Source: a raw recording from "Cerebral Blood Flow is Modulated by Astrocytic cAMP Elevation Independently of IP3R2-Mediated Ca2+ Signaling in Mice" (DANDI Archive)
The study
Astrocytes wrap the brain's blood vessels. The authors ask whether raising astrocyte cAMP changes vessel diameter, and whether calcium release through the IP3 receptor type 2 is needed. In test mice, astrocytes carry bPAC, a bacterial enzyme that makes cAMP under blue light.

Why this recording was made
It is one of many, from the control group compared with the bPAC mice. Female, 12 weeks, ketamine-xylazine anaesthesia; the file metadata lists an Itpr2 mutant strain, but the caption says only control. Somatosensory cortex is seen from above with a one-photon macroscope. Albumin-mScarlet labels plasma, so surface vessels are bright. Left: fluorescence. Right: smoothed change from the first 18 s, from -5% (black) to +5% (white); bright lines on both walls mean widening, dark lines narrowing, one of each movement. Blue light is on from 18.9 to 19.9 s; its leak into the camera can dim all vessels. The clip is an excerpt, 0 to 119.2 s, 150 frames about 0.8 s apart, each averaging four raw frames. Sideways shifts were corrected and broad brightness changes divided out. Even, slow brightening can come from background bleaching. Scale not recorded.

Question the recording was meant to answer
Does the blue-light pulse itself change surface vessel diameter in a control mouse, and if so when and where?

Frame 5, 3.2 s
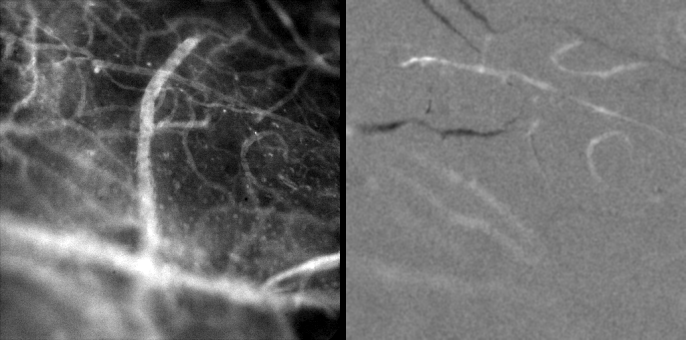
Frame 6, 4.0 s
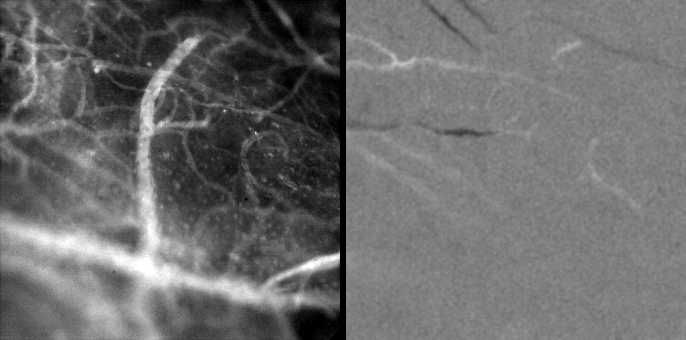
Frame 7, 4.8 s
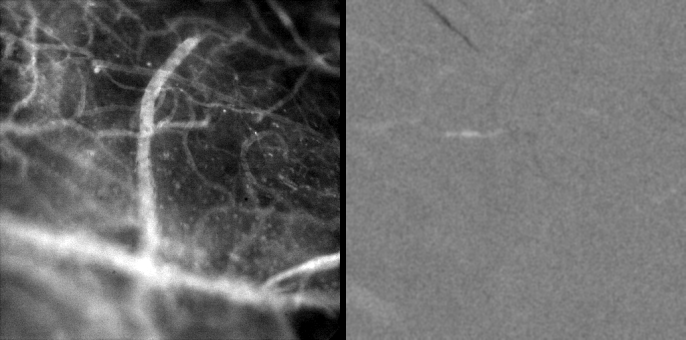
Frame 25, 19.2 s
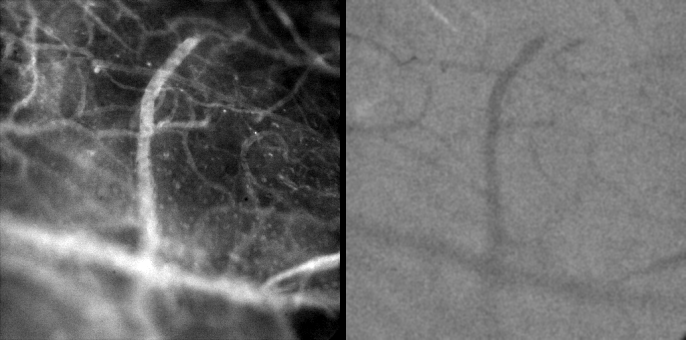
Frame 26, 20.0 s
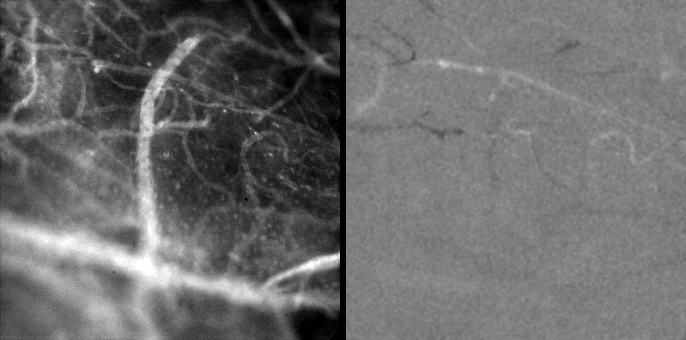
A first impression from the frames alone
The fine network repeatedly switches into nearly the same two-signed pattern of blood content, and each switch plays out in the same order. Seen: at 3.2, 20.0, 45.6 and 104.8 s the long thin vessel and hooked vessel brighten while the transverse vessel darkens. One frame later the brightness has passed the fork or reached side branches, and by about 1.6 s the inner transverse vessel has turned from dark to bright. The trunk and thick branch show no wall lines. Known: albumin stays in plasma, so a single-band brightness change can report red-cell fraction. Inference: one upstream pressure or flow transient (a sigh, a missed beat or a brief feeding-artery tone change) probably redistributes red cells through a fixed network, which then acts as a signature of the event. The near-identical replay and its restriction to fine vessels, possibly meningeal, are not explained by the background. In a one-photon plasma-label assay, such events could be mistaken for fast diameter responses.

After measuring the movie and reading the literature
Thin surface vessels replay one blood pattern
In one anaesthetised mouse, thin vessels over the brain brightened or dimmed together in nearly the same pattern at seven moments in two recordings, perhaps because the mix of red cells and plasma in them shifted, while the large vessels nearby barely changed.

The cause was not tested. There is no heart, breathing or pressure record, no labelled red cells and no depth measurement, and no second mouse firmly repeats the pattern. What follows concerns seven events in two recordings of one mouse.

Plasma carries the label and red cells do not, so a thin vessel can brighten with more plasma and dim with more red cells. Here the large vessels stay steady while fine vessels near and over them switch together for one to two seconds.

The observation holds. At 3.2, 20.8, 45.6 and 104.8 s, in 4 of 4 events, a long vessel and a hooked vessel brighten while a transverse vessel dims by over 1%. Peak frames resemble one another (r=0.42-0.59), while mirrored templates never exceed 0.10. Pixels chosen from one event find the others in the raw-brightness panel: clearly from two events, marginally from the third tried (P=0.04). The fork lags by about a frame in 4 of 4 events. The replay is similar, not identical: a blurred pair of vessels is nearly absent from two events, and a descending vessel varies in sign.

A second recording of the same field at another focus shows the pattern three more times, with template matches up to r=0.69 against 0.15 for controls. Its fork lag appears in 2 of 3 events. In all 7 events the inner transverse vessel turns from dark to bright within two or three frames, individually by 1.3 to 3 sd.

Other mice do not settle the matter. One control shows a two-signed pattern with hand-drawn regions but fails the blind test. Two bPAC mice show none, and one control is too shaken to judge.

Movement is unlikely, since shifts are ordinary and the large vessels show no wall lines, but sharpness is somewhat raised at most events. Averaging blurs the order; it would not give neighbours opposite, repeatable signs. Light is not needed for most events.

A shared upstream transient redistributing red cells fits best, at about even odds. Redistribution at forks is known, but a uniform flow increase gave uniform changes in vitro, so brief diameter changes of the fine vessels remain a strong rival. The network may be meningeal: its signal crosses the trunk undimmed in 2 of 3 events checked, and a related preparation leaves dural vessels visible.

The source paper could not be read, and the record does not mention this. In this assay, a fast brightness change in a thin vessel need not be a light response.

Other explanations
1. Brief diameter changes of the fine vessels themselves, of mixed sign (about 30%). For: dural vessels are reported to constrict mostly and sometimes dilate while pial vessels dilate (PMC4181491). Against: lasts about 1.6 s, moves along vessels, overshoots. Not excluded, since single-band signals cannot tell bore from haematocrit.
2. Spontaneous red-cell fluctuation at forks with no outside trigger (about 10%). For: known in such networks (PMC6750893). Against: separate vessels switch in the same frame.
3. Movement, tilt or focus (about 7%). For: sharpness is raised 1.7-3.5 sd at the four events here, and 3.0, 2.3 and 0.0 sd at the three in rec_16130149; frame 27 lies at the 94th percentile of shift. The bright lines themselves raise sharpness. Against: large vessels show no wall lines, and neighbours change in opposite directions.
4. Blue light (about 3%). One event follows the pulse by about a second, and rec_16130149 also has one 3 s after its pulse; but 3 of 4 events here and 2 of 3 there fall before it or more than 20 s after it.

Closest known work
Nearest: PMC6750893 (opened, passages). Same: red cells redistribute at forks in brain microvessel networks, raising cell content in one branch and lowering it in another; it says temporal fluctuations in such networks remain poorly known. Differs: time-averaged capillary flow, largely simulated. Left as new: several fine surface vessels switching together, with the same signs, at repeated moments.
PMC7571285 (opened, passages): microchannels; local dilation gives uneven, global increase gives uniform red-cell change. Steady states; partly against a purely global cause.
PMC4181491 (opened, whole abstract): dural vessels mostly constrict, few dilate, pial dilate. Awake, running, diameter.
PMC10487464 (opened, passages): same label and thinned skull, awake, arteriole diameter only.
PMC3938546 (not opened, abstract): opposite meningeal and cortical responses to a nitric oxide donor.

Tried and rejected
Registration jumps: residual shift is ordinary at events, but shifts had been corrected before we saw the movie, so a corrected body movement such as a sigh cannot be ruled out. Tile-wise phase correlation mostly returned zero and is not used. Trunk widening: 3.4% at frame 5 is under 2 sd (noise 1.9%) and not repeated (-1.9, 0.0, +1.2%); in rec_16130149 event frames stay within 0.45% (noise 0.35%).
Projection, averaging, excerpting: this is a single-plane surface view, not a projection of depths, so overlaps in depth can superpose vessels. Averaging four raw frames (0.8 s) and a 600-of-1600 excerpt cannot give opposite repeatable signs in neighbouring vessels, but they blur the order and could alias heartbeat or breathing; intervals are irregular (17.6, 24.8, 59.2 s), which argues against simple aliasing. Background division is broad and does not follow thin vessels. The effect survives on the left panel without the long temporal filter.
First regions in rec_16130161 were misplaced and found nothing; corrected ones found the pattern; the blind test did not. Searches on cardiac pauses, sighs and plasma boluses found nothing relevant.

